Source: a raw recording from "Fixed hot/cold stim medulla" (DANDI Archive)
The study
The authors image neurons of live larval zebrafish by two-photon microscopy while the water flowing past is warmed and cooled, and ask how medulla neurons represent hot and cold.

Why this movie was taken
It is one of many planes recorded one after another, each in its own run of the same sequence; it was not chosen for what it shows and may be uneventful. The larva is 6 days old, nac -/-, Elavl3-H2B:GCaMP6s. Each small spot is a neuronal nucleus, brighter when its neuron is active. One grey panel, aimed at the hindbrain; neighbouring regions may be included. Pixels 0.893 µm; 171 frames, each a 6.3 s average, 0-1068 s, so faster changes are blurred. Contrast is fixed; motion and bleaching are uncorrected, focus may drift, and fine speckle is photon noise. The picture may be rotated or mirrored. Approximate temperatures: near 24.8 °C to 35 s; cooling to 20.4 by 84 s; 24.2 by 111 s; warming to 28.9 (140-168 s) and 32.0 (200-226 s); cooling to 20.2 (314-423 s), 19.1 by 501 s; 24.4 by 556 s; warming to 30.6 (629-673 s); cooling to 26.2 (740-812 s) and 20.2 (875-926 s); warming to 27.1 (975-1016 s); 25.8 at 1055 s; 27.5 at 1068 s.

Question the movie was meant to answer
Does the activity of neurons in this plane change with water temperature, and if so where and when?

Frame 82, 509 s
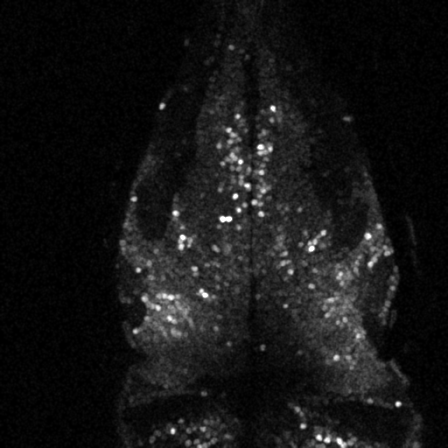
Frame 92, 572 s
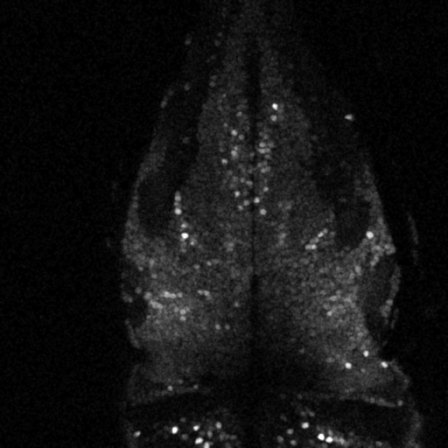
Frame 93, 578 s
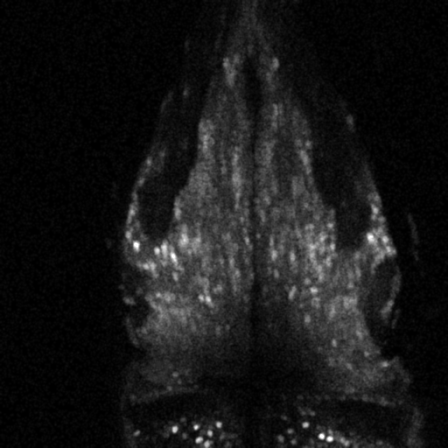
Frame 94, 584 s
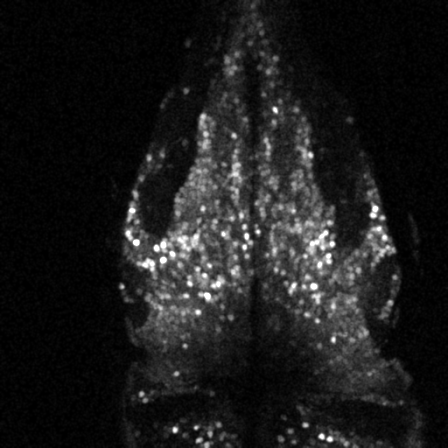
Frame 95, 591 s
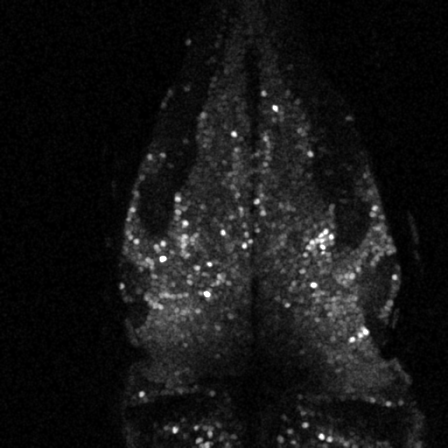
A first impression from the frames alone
A movement burst in neutral water leaves part of the 'warm' pattern behind, before any warming. Seen: at 572 s (about 24.5 °C) the clusters are sparse and the warm-associated neuron beside one of them is not evident. After the burst at 578-584 s, with water still near 24.6 °C, the view at 591 s resembles the one at 182 s in 29 °C water: fuller clusters and some of the same extra nuclei. The warm-associated neuron is clearly bright at 609-635 s, before or just at the start of the second warming. Inference: either these cells carry a motor or arousal state that heat also evokes and that outlasts the burst by tens of seconds, or the burst moved the brain to the depth it takes in warm water. Both readings weaken pure heat tuning, and the episode is a natural control within the movie. It also qualifies my earlier claim that this neuron is the best single warm-tuned candidate.

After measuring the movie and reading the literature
Few heat-responsive neurons outlast a neutral-temperature burst
In one larval zebrafish, 6 of 38 heat-responsive nuclei brightened at a sudden burst of activity in neutral water and stayed bright for about 40 seconds or more while most others went dark within seconds; this was seen once, and its cause is untested.

Limits first: this is one event in one plane. Persistence did not exceed chance in plane 5, the only other movie with a usable neutral burst (3-4 of 32 cells after it, 1-3 of 32 in burst-free windows). No tail recording, paralysis or structural label was available.

At 578-584 s, in water near 24.6 °C, one frame is smeared and the next is filled with bright nuclei. The reader proposed that this left part of the warm pattern behind, through a lasting neural state or a displaced brain.

The persistent cells are real signals. The single neuron beside the right cluster climbs from about 130 to about 800 over 30 s; two right-cluster cells jump at 591 s and hold to 622 s. But they are few. Of 38 warm-selected nuclei the median reaches 0.6 in the burst and 0.15 by 597 s; 6 of 38 persist. Overall resemblance to the image near 182 s is no stronger than at burst-free 113-138 s.

Displacement by the burst is not the main cause: planes 2 and 15 make the same 1 µm excursion at the same time without it. Judged by dim structure, frames after the burst match neutral 113-138 s at 0.95-0.99, and there all six cells are low. This approximates the comparison the reader asked for, on a minority of pixels. Drift is not fully excluded: five of the six go off together at 635-647 s, as the image shifts back and warming starts.

A burst-linked activity change is therefore the best account, at about 55%. All six onsets fall within four frames at the burst, and 7 of 38 cells switched on across it against 0-1 of 38 in three overlapping quiet windows. Against it, warm-period bursts do not reproduce a long tail, six warm cells also rose between two other neutral periods, and main against plane 2 is not significant (p=0.42).

Most of the warm-selected population fires briefly with neutral bursts in this plane and plane 5. In these two planes some apparent heat coding is plausibly movement-related, which fits the known effect of temperature on swimming (PMC8456632). Movement is inferred from smear.

The single neuron also rises in cold and is off by 320 s in 31 °C water, so it is a poor pure-warm candidate, as the reader suspected. I found no account in the record; no source paper was available. The transient is ordinary; the slow subset is an unproven lead.

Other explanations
1. The burst displaced the brain to its warm depth: about 5% as main cause. For: y moves from about 0 to -1.2 px, and masked structure falls to 0.92-0.94. Against: planes 2 and 15, with no burst at 578 s, make the same y excursion on the same schedule.

2. Rig-locked focus drift, independent of the burst: about 20%. For: drift is real; structure falls to 0.74-0.80 between 546-571 s and 641-647 s, and five cells go off during the return shift. Against: all 6 onsets align with the burst; at matched burst-free frames all 6 are low; (236,330) is on at 1011-1024 s and off at 1042-1055 s at similarity 0.69-0.73. Limit: only 18-33% of pixels were usable, and no axial reference exists.

3. Coincidence or delayed temperature response (24.4 to 24.9 °C): about 15%. For: 6 of 38 warm-selected cells also went up between 1-31 s and 113-138 s with no neutral burst (after a cold pulse). Main 6/38 against plane 2 1/17 is not significant (p=0.42). Pooling burst planes 10/70 against others 2/73 gives p=0.016, but is post hoc, mixes fish, and plane 5 alone fails its own null. Against: tight onset.

4. GCaMP decay alone: about 5%. Against: most neighbours fall within two frames and the single neuron climbs for 30 s.

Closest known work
PMC8456632 (opened at passages), the nearest: bath temperature shifts larval swim statistics (interbout interval, turn fraction, flipping), discussed as a global drive. Same: warmth changes movement, so warm-period bursts are expected. Different: free swimming, no imaging, no neutral-burst comparison. Left as possibly new: a few hindbrain nuclei that are active in warmth and stay active after a neutral burst, seen once.
PMC6134141 (opened at passages): hindbrain calcium activity with tail recording during visually driven swimming. No temperature; the passages read do not address persistence over tens of seconds.
PMC12393609 (opened at passages): brain-wide imaging in tail-free larvae; nothing matching in those passages.
PMC7729299 (search abstract only): aversive chemical causes enhanced locomotion for 30 min or more; different stimulus and timescale.
From memory, untested: studies of heat-evoked swimming that separate heat and motor cells.

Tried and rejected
- Burst-caused displacement: rejected as main cause (burst-free planes drift alike).
- Whole warm pattern left behind: rejected by the population median.
- Simple post-burst rebound: burst-triggered averages in warm are modest or absent.
- Cold cells as control: 0 of 65 switched on in main, but 6 of 60 in plane 5, so specificity does not hold across planes.
- Sliding null: first version had almost no windows; a shorter one gave 3 overlapping windows in main and 3-10 in other movies.
- Could raw-data handling produce it? Averaging 15 frames blurs the burst and limits timing to 6.3 s; smoothing and fixed contrast cannot select 6 cells. Clipping flattens the brightest values. Uncorrected motion and focus drift remain the serious concern. Warm cells were chosen using 835-867 s as baseline, so low values there are not independent evidence.

